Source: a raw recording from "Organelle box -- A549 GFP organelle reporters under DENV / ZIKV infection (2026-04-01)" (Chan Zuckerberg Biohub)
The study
Live A549 human lung adenocarcinoma cells, each well carrying one GFP-tagged organelle marker (SEC61B, TOMM20, EEA1 or CLTA), were imaged in 3D every 6 hours on a spinning-disk confocal, either uninfected or infected with Dengue or Zika virus, with two replicate wells per condition for each marker.

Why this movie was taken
It is one field of an uninfected control well (D2), a reference for the infected CLTA wells; nobody chose it for what it shows. Left: GFP-tagged CLTA, a marker for clathrin-coated vesicles, as a maximum projection that may not span the cells' whole depth, shown at gamma 0.7 and fixed contrast; the brightest parts can saturate. Right: label-free phase, one plane, reconstructed from brightfield. There are only 4 frames, at 0, 6, 12 and 18 h after the first frame; 0.352 µm per pixel. Cells can move, divide or detach unseen between frames. Bleaching, drift and focus are uncorrected. Nuclear and membrane predictions made by the archive are not shown.

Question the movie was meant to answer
Without virus, how do the distribution and brightness of the CLTA signal, and the shape, number and arrangement of the cells, compare from frame to frame over 18 h, and does anything change?

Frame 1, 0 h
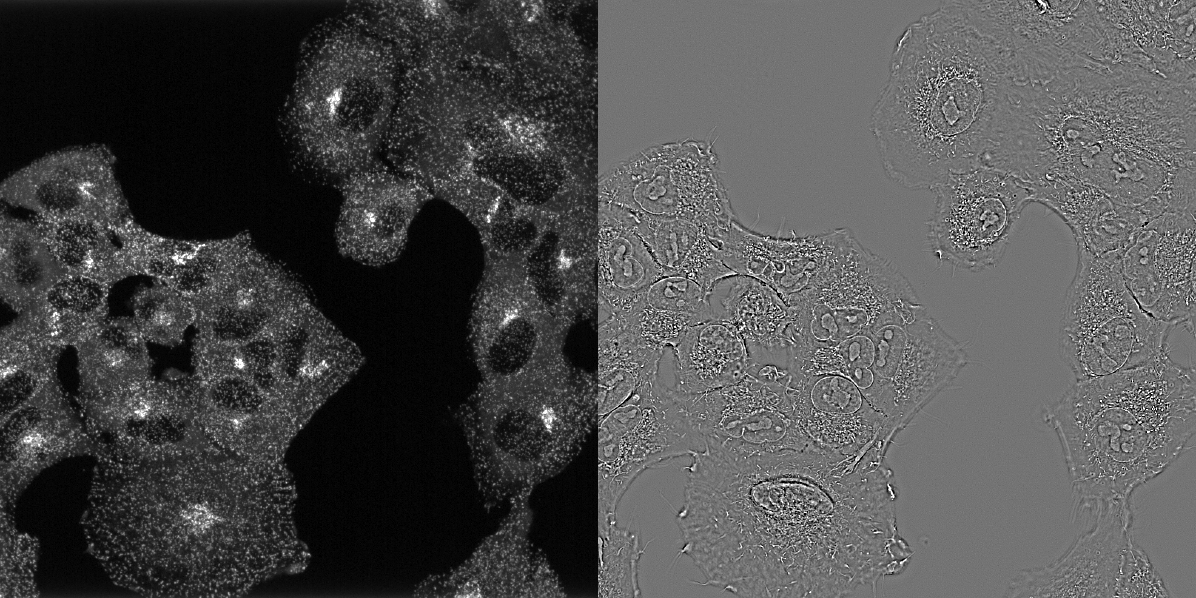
These A549 lung epithelial cells hold an assembled population of clathrin coats, and this uninfected well shows what that looks like without virus. CLTA is a clathrin light chain; it binds the heavy chains in three-legged triskelia that assemble into coats around budding vesicles. In mammalian cells generally, coats at the plasma membrane draw in receptors such as the transferrin receptor, while coats at the trans-Golgi network and endosomes sort cargo such as lysosomal enzymes. A plasma-membrane coated pit lasts about a minute in other cultured cells and flat plaques several minutes [PMC2731173], so frames 6 h apart can compare the coat population but cannot follow individual coats or show that traffic is running. Dengue and Zika viruses commonly enter through clathrin-coated pits, which makes this baseline useful.

Coats occupy two sites. CLTA puncta are scattered across the cells out to their free edges, probably coated pits and vesicles, and most cells also have a bright cluster beside the nucleus, probably trans-Golgi and recycling-endosome coats. The haze between puncta fits unassembled cytosolic clathrin. Nuclei largely exclude it, and puncta over them probably lie above or below in the projection.

The cells cover about 62% of the field as two islands, and the left one has holes of bare substrate between its cells, leaving room to spread or divide. Phase shows mostly flattened interphase cells with intact nuclei and clear nucleoli, with no evident widespread death. One very large cell in the right island appears to hold two nuclei.

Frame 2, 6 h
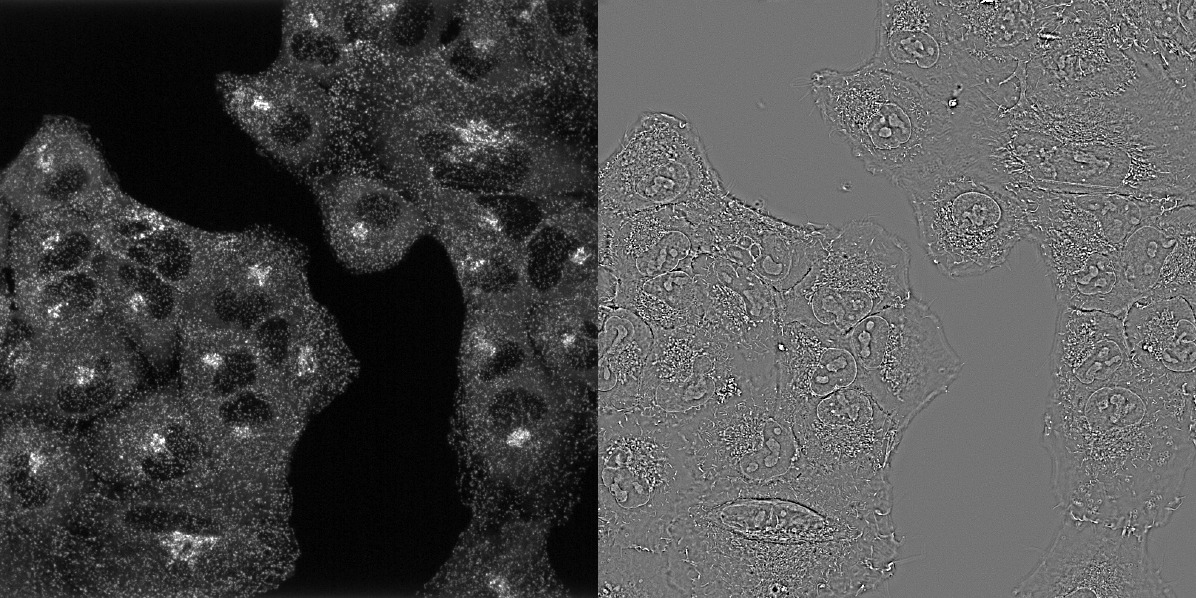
The cells have spread and rearranged over the six hours, while their clathrin system has held its layout. They now cover about 72% of the field, up from 62%. Inside the left-hand island, cells have closed most of the gaps that exposed substrate at 0 h, probably by extending lamellae and sealing new contacts; a dim patch where the largest gap lay suggests a thin cell sheet with few coats. The islands have drawn nearer, from about 17 to 8 µm at their closest, where a rounded cell of the right island projects toward the left one. Above it, the broad cell on the same margin has pulled in its wide lamella and moved outward, drawing its leading side into a point.

CLTA puncta still reach the free edges and bright clusters still sit beside most nuclei; the puncta and brightest clusters are slightly dimmer, by about a tenth, which bleaching or focus could cause. In the pointed cell the cluster lies between nucleus and tip, but it was already on the free-edge side at 0 h, so this cell kept an existing polarity. In the cell at the left island's apex, by contrast, the cluster appears to have swung round the nucleus. Golgi often reorients as cells migrate, which may explain this. No mitotic or dying cells stand out, though a division between frames could be missed.

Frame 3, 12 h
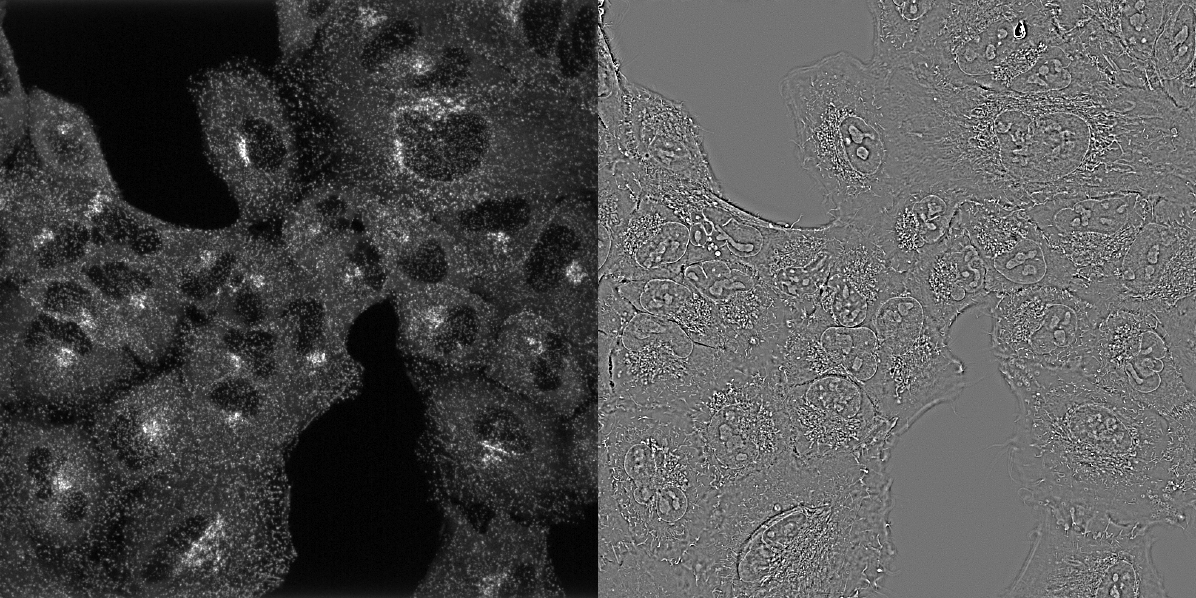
The two islands have joined: cells from both sides now meet across the middle of the gap, leaving open substrate above and below this bridge, and cover has risen to about 81% of the field. Cells probably crawled forward on lamellae and made new contacts, though small dark patches along the seam may be gaps or very thin cell sheet. The smoothly curved upper margin could reflect a tensioned actin cable, which is unlabelled here.

The rounded cell that projected toward the left island at 6 h, with its single round nucleus, is no longer distinct. Near its place lie two smaller cells side by side, each with a lobed or segmented nucleus and its own CLTA cluster. They could be its daughters after an unseen division that left abnormal nuclei, or neighbours that rearranged.

CLTA puncta populate the bridge and most clusters remain beside nuclei, so the coat population is maintained as cells make contact. The brightest CLTA structures continue to dim, to roughly four fifths of their 0 h intensity, while the cytosolic haze falls less. The formerly pointed cell has broadened; its cluster is now a compact strip still on the nucleus's free-edge side. In the large upper cell, which already seemed binucleate at 0 h, the cluster curves around two closely apposed or fused nuclear areas.

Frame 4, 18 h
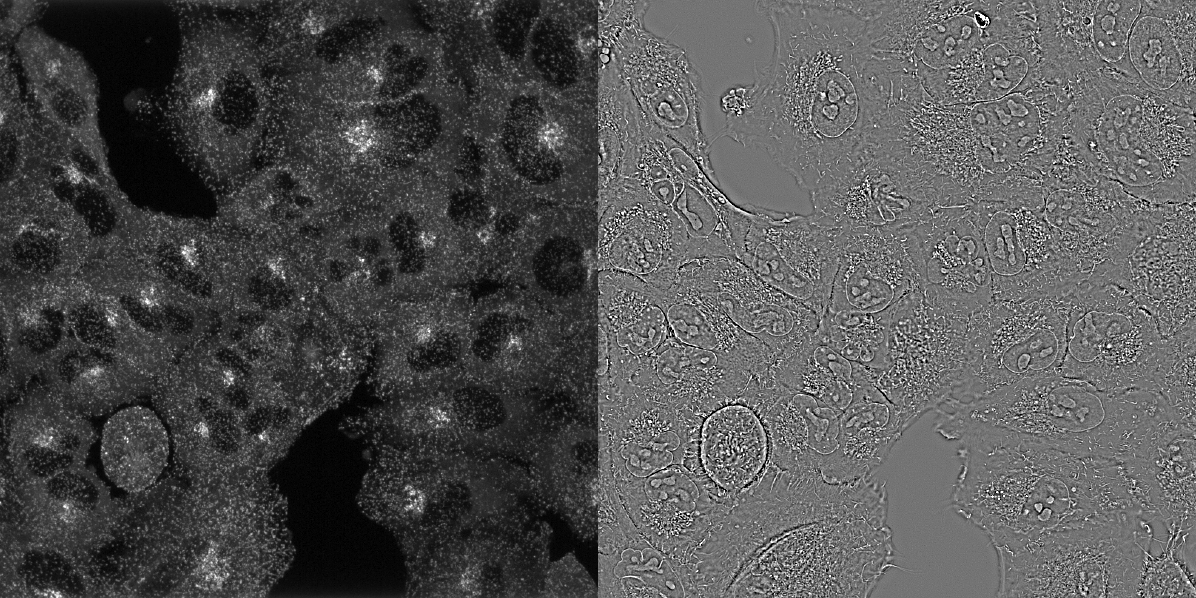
The monolayer has kept closing, to about 91% of the field, while at least one cell has probably entered mitosis. In the left island, where a flat cell with a nucleus and a cluster lay at 12 h, a cell has rounded into a smooth oval about 32 by 24 µm that pulls away from its neighbours, and its CLTA puncta fill the whole outline with no nuclear void or perinuclear cluster. Nuclear-envelope breakdown and mitotic Golgi dispersal would explain this, and a brighter haze toward one end might be clathrin on the spindle, where it is found in other dividing cells [PMC2518958]. No chromosomes are resolved, so a dying cell cannot be excluded, though the smooth outline and retained puncta argue against it. A second, still-spread cell at the bridge's lower margin has lost its visible nuclear outline; its compact cluster has scattered into fragments around a small starburst of haze. This could be earlier mitosis, though overlying granules may hide the nucleus.

The bridge has widened: cells now fill the notch at the top of the lower gap, and the small dark patches along the seam have largely gone. The neighbouring pair there keep segmented nuclei. The formerly pointed cell has spread further into the upper gap, its cluster still on the free-edge side. A granular body there, with dim CLTA signal, is probably a shed cell fragment.

Elsewhere, puncta and juxtanuclear clusters persist in place. Over 18 h the brightest CLTA structures dimmed by about a quarter and typical puncta by about a sixth, with little loss of haze; other uninfected fields dim similarly, so this belongs to the baseline.

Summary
These A549 cells kept a two-site clathrin layout while their epithelial sheet closed. CLTA light chains join triskelia that coat budding vesicles, and each coat lasts only about a minute to several minutes in other cultured cells [PMC2731173], so the persistent pattern reflects a population being replaced. In every frame, puncta, probably coated pits and vesicles, reach the free edges, and brighter clusters, probably trans-Golgi and endosomal coats, sit beside most nuclei.

At 0 h the cells formed two islands covering about 62% of the field, the left one containing several gaps. By 6 h most of those gaps had closed, cover was 72%, and the islands had come within about 8 µm of each other at a rounded, projecting cell. By 12 h they had joined across a bridge (81%), probably by lamellar crawling and contact formation. By 18 h the bridge had widened (91%) and a cell in the left island had rounded, probably in mitosis, its puncta spread throughout and its juxtanuclear cluster absent; a second, still-flat cell may be at an earlier stage. The coat population was therefore maintained through spreading and contact, although coat turnover was not observed.

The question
The movie answers partly. CLTA distribution is qualitatively stable in all four frames: edge-to-edge puncta, haze and juxtanuclear clusters, with individual clusters changing shape and position. The rounded cell at 18 h is the clear exception, with the possible early mitotic cell a weaker one. Brightness does drift down: the brightest structures lose about a quarter of their intensity over 18 h and typical puncta about a sixth, while the haze changes little. Two other uninfected fields, one from the same well and one from the other, show a similar fall in bright structures, so it is a baseline trend that infected wells must be compared against. Bleaching, focus and cell thickness cannot be separated from a real shift of clathrin off coats, and saturation at 0 h may hide part of the fall.

Cell arrangement clearly changes: gaps close by 6 h, islands join by 12 h, and the bridge widens by 18 h. By eye, nuclei rise from roughly 30 to 40 while covered area grows by nearly half, so density within the sheet changes little; division and immigration cannot be separated. There is no evident widespread death. One field cannot represent the well or establish the difference from infection.

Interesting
1. The cell that is pointed at 6 h keeps its CLTA cluster on the free-edge side of its nucleus in all four frames, before, during and after its change of shape. This could mean Golgi and recycling traffic stably polarised toward open substrate, with no sign that it reoriented here. Confidence is low to moderate, from one cell whose identity is inferred. Test: image every 5–10 minutes with a Golgi marker, measure cluster angle against movement, and perturb Cdc42.

2. The rounded cell at 18 h retains many CLTA puncta but no cluster. Mitotic Golgi dispersal is likely. In HeLa cells coated pits persist in early mitosis but uptake is reported to stop [PMC3924242], while other work describes endocytosis as maintained throughout the cell cycle; whether these pits internalise cargo is unknown. The off-centre haze in it, and the starburst in the second cell, might be spindle clathrin. Confidence in mitosis is moderate for the rounded cell, low for the second. Test: add DNA and tubulin dyes, then combine surface-focused imaging with transferrin uptake.

3. Some cells look multinucleate or have lobed nuclei: the large upper cell, apparently binucleate from 0 h, and two neighbouring cells in the bridge with segmented nuclei at both 12 and 18 h. The pair lie near where a cell with one round nucleus stood at 6 h, so they could be daughters of a faulty division; failed cytokinesis could explain the large cell. Overlapping neighbours remain possible. Confidence is low. Test: DNA and membrane labels in 3D, with lineage tracking.

